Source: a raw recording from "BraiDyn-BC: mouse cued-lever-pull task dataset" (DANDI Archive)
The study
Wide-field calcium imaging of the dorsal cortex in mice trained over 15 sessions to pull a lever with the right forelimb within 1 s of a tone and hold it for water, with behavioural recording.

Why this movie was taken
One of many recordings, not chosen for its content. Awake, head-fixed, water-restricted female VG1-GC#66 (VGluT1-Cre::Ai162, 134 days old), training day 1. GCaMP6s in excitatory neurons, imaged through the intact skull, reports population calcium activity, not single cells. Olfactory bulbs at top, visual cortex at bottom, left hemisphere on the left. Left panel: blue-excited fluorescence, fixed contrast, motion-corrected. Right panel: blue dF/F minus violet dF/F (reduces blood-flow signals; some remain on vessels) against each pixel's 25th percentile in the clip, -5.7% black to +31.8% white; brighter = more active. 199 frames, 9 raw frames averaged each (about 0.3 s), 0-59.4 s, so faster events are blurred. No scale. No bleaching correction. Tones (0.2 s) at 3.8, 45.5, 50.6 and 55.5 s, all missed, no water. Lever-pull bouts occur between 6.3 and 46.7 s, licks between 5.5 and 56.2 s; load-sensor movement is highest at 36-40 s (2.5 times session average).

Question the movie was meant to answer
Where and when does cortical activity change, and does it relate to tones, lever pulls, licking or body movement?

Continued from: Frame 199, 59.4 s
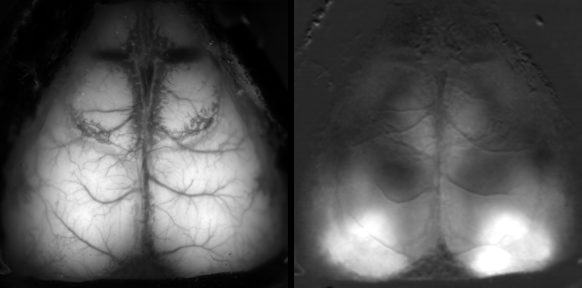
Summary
Excitatory neurons of the dorsal cortex share long-range, callosal and arousal-related drive, while each area also follows its own sensory or motor input. GCaMP6s reports the pooled result, with slow decay and some blood-flow residue. Over this minute the cortex moved among a few recurring, largely bilateral states.

- Cortex-wide bursts rose and fell within about a second (1.5, 3.3, 9.0, 18.3, 24.0 and 52.5-52.8 s). Those at 9.0, 18.3 and 24.0 s came in the same 0.3 s frame as the onset of a pull bout, with motor cortex stronger on the left (31/25%, 28/25% and 22/19%).
- A limb and trunk somatosensory state, often with lateral sites, appeared at 6.3, 20.1, 27.6, 32.1, 36.6-39.3, 42.0, 46.2, 48.9 and 56.4 s, mostly with pulling, licking or body movement.
- Visual surges of about 25-30% lasted one or two frames (1.2, 7.2, 12.3, 16.2, 19.5, 21.9, 34.2, 43.8, 50.7 and 59.4 s), usually with limb cortex low.
- Troughs often followed activity (4.8, 8.7, 25.2, 36.0 and 54.3 s), probably through reduced firing deepened by delayed blood volume.

Retrosplenial cortex could lead alone (10.8 and 55.2 s), so no single global signal explains the activity.

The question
Partly answered. Body movement has the best support: limb cortex averaged over each 2 s follows the load sensor across the clip (r 0.82, and 0.71 without 36-40 s), and it follows licking with a short delay (r about 0.5). Lever pulls matter in two ways. Three of the six bursts start with a pull, and after pulls the forelimb part of limb cortex shifts toward the left, opposite the pulling limb (clear at 6.6, 9.0, 41.7 and 47.1 s). Yet most of the 16 pull bouts bring no burst, and three bursts have no pull, so neither requires the other. Pulls, licks and body movement overlap and cannot be fully separated here. Tones have no demonstrated response: the visual surge at 50.7 s begins before or with its tone and resembles surges without tones, and the activity after 45.5 s coincides with licking. Four missed tones and no rewards cannot test learning.

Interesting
1. Abrupt bursts at pull onset. They may be movement commands with arousal, or spontaneous discharges that jerk the limb. In a resting recording of another mouse, 10 of 14 abrupt frontal bursts also fell within 0.3 s of a pull onset, so task learning is not needed. Interictal-like events occur in some GCaMP6 lines, typically anterior and bilaterally symmetric; none were seen in seven Slc17a7(VGluT1)-Cre;Ai95 mice, and the tables checked do not list Ai162 (PMC5604087). The left bias favours movement; confidence is moderate. Test with electrocorticography, electromyography, and lever and image timing at full frame rate.

2. Visual surges without a recorded cause. They do not cluster at pulls, licks or tones, and several come when the load sensor is quiet (34.2 and 59.4 s). Eye movement, blinking, arousal or a spontaneous wave are candidates. The fine skull-edge shifts seen with them follow where the cortex brightens, probably through image alignment, so they are not evidence of movement. I am confident of the pattern, not the cause. Test with eye and pupil video, and in darkness.

3. Olfactory bulbs follow limb cortex by about 0.3-0.6 s (r about 0.7), but also brighten without it (51.9 s) and darken in some visual surges (16.2 and 34.5 s). Sniffing may accompany body adjustment; delayed blood flow is an alternative. Confidence is low to moderate. Test with a nasal airflow sensor, nostril block and a calcium-insensitive fluorophore.

